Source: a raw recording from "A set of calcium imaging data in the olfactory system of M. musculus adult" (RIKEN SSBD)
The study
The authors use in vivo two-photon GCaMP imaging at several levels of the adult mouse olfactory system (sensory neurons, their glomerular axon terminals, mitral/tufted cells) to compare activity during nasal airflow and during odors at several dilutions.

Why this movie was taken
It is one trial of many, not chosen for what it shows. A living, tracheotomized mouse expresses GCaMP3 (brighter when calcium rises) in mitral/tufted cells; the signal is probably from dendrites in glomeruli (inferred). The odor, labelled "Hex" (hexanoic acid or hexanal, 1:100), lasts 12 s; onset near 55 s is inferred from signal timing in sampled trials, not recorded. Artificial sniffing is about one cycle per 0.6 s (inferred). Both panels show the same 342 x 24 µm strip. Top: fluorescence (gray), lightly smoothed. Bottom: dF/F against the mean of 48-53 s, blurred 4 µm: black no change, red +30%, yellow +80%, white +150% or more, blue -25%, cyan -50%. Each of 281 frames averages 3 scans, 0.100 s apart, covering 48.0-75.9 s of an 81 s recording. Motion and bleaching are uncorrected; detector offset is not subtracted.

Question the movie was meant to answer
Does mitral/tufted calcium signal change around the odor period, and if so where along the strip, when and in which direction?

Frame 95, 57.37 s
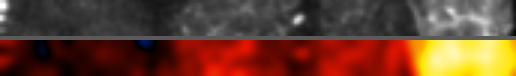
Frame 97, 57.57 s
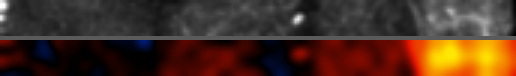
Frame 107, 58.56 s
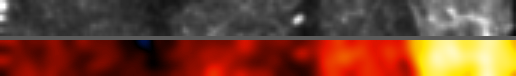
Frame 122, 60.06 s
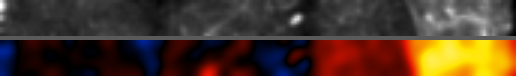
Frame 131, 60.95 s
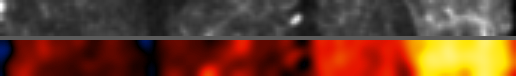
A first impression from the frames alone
Weakly driven neighboring glomerulus crests about 0.16 s after the strongly driven one in every sniff. The frames show far-end pulses leading and neighbor pulses following by 0.1-0.2 s over many consecutive sniffs. At 62.35 s the far end is already deep in its trough while the neighbors are still near their crest. Notes record a similar delay in the sister trials checked. A lag this regular rules out scattered light and suggests that odor strength or receptor identity is written into sniff phase. Inference: lower-affinity receptors crossing threshold later, or slower intraglomerular or inhibitory dynamics. GCaMP3 kinetics that depend on calcium level could contribute, since a smaller response may appear to peak at a different time.

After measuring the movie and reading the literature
Neighboring glomerulus peaks later within each sniff
In one strip of one mouse's olfactory bulb, the less strongly odor-driven of two adjacent smell-processing units peaked about 0.17 seconds after the other in all 68 artificial sniffs measured over four repeat trials; unit-specific timing within a sniff is already well known, and the cause here is untested.

Untestable here: the dilution test that would decide the affinity mechanism, unaveraged scans and the pump trace. What follows is one strip, one mouse, one odor dilution, four trials.

The strip of mitral/tufted tufts in a tracheotomized mouse pulses once per 0.6 s artificial sniff. The far-end glomerulus is driven strongly, its neighbor less. The neighbor follows in 68 of 68 odor sniffs, by 0.17-0.18 s in each trial; cross-correlation gives 0.16-0.17 s. Halves of one zone differ by 0.022 s or less. Phase is flat within zones and steps at the border; sniff-locked motion is at most 0.07 px. Trough, half-rise and crest all lag (0.13-0.16, 0.16-0.19, 0.18-0.20 s), as does the first odor sniff (0.17-0.21 s, coarse sampling). Simulated saturation moves the far-end waveform by at most 0.036 s. Three-scan averaging affects all zones alike, and scan-line order could add at most about 0.035 s. So the observation stands for this pair of glomeruli.

The reading is only partly supported. Before odor the neighbor follows the far end in just 20 of 44 sniffs, with the far end nearly silent. The left, center and neighbor zones already follow airflow, the neighbor behind the center in 40 of 44 sniffs. With odor the neighbor grows and moves 0.07-0.12 s later. The lag thus joins a pre-existing airflow phase with odor-induced timing. Strength does not simply set order: the center is weaker than the neighbor yet earlier in 54 of 68 sniffs. Evidence the other way: the far end is both strongest and first in all four trials, and before odor the center is stronger in 41 of 44 sniffs and earlier in 40. So 'weaker is later' is neither established nor excluded. If odor and airflow responses add, the odor part in the other zones follows the far end by 0.17-0.24 s, compatible with late, low-affinity input. Inhibition from the far end would have to act before its own crest, which is harder to fit. These mechanisms are inference.

Little is new. Homma et al. (PMC6397951) report glomerulus-specific latencies across about 150 ms; PMC8059884 reports the same diversity on mitral/tufted tufts; PMC12236928 reports larger responses starting earlier. The likely source, Iwata et al. 2017, is titled for sniff-phase coding of odor identity, but I could not open it. Only the numbers for this pair remain. Verdict: a clean, repeatable instance of a known phenomenon, cause open.

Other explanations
1) Lower-affinity receptors crossing threshold later (first reader): fits F versus N, and the vector-subtracted odor component lags F by 0.20-0.22 s in N, 0.17-0.19 s in C, 0.20-0.24 s in L (assumes additivity). Needs a dilution test, not runnable. About 45% as contributor.
2) Lateral inhibition cutting the early part of the neighbors' wave: a component added at F+0.2 s equals one removed at about F-0.1 s, so inhibition would have to precede F's own crest, and N's mean rises. Fast feed-forward inhibition is not excluded. About 20%.
3) GCaMP3 nonlinearity: simulated saturation or its reversal applied to F moves its features by at most 0.036 s, mostly under 0.02 s; inside F, columns of differing amplitude share a phase within 0.005-0.013 s sd. Too small alone. In trial 20 amplitude and phase within F do correlate (r -0.79, over a 0.0126 s spread). Calcium-dependent decay kinetics were not simulated. At most 10% as main cause.
4) Motion: shift at most 0.07 px; under 3%.
5) Scattered light: would pull N toward F's phase; under 3%.
6) Different mitral/tufted mix per glomerulus: untestable here; about 10%.

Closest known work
Nearest opened: PMC6397951 (Homma 2019): glomerulus-specific onset latencies spread over about 150 ms; same scale, but juxtaglomerular cells and onsets. PMC8059884 (opened): glutamate on mitral/tufted tufts; glomeruli activated by one odorant differ in onset latency and rise time; different sensor, mostly 0.25-0.5 Hz inhalation. PMC12236928 (preprint, opened): larger glomerular responses start earlier, pre- and postsynaptically, the relation the reader proposed; many glomeruli and concentrations. PMC6597857 (opened): inhalation-linked latency diversity under artificial inhalation, attributed partly to sensory input; 0.25 Hz. PMC7378796 (opened): sensory and mitral/tufted calcium locked to sniff phase without added odor. Also opened, less close: PMC3610170, PMC6325545. Not accessible: Iwata 2017; Spors 2006 (PMC6674558). Left as new: only the numbers for this one pair; no new phenomenon.

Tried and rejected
Rejected as main cause: motion, pixel saturation, scattered light, static indicator saturation. Strength-sets-lag rule: not upheld across zones or sniffs during odor, but consistent with C versus N before odor. Post-odor F phases discarded (0.3-0.7% modulation). Lag drift over the odor period (r with sniff number 0.02, 0.58, 0.72, 0.46) is positive in three trials, absent in the main one; not explained. A check folded waveforms failed (NaN) for trial 17; a check replaces them. Off-frequency phase-locking was an uninformative null, not used. C versus F is feature-dependent: trough lag 0.03, half-rise 0.06-0.08, crest 0.09-0.10 s, so its 0.05-0.07 s phase lag partly reflects waveform shape. 
Data processing: each frame averages 3 scans, a 0.1 s smoothing equal for all zones, which blurs onsets but cannot create a relative lag. Within-scan line order could offset zones by at most one scan, about 0.035 s at the record's 28 Hz, and is constant, so it cannot explain 0.17 s. 8-bit display, gamma and compression could distort shape slightly. The 48-76 s excerpt includes the whole odor period.

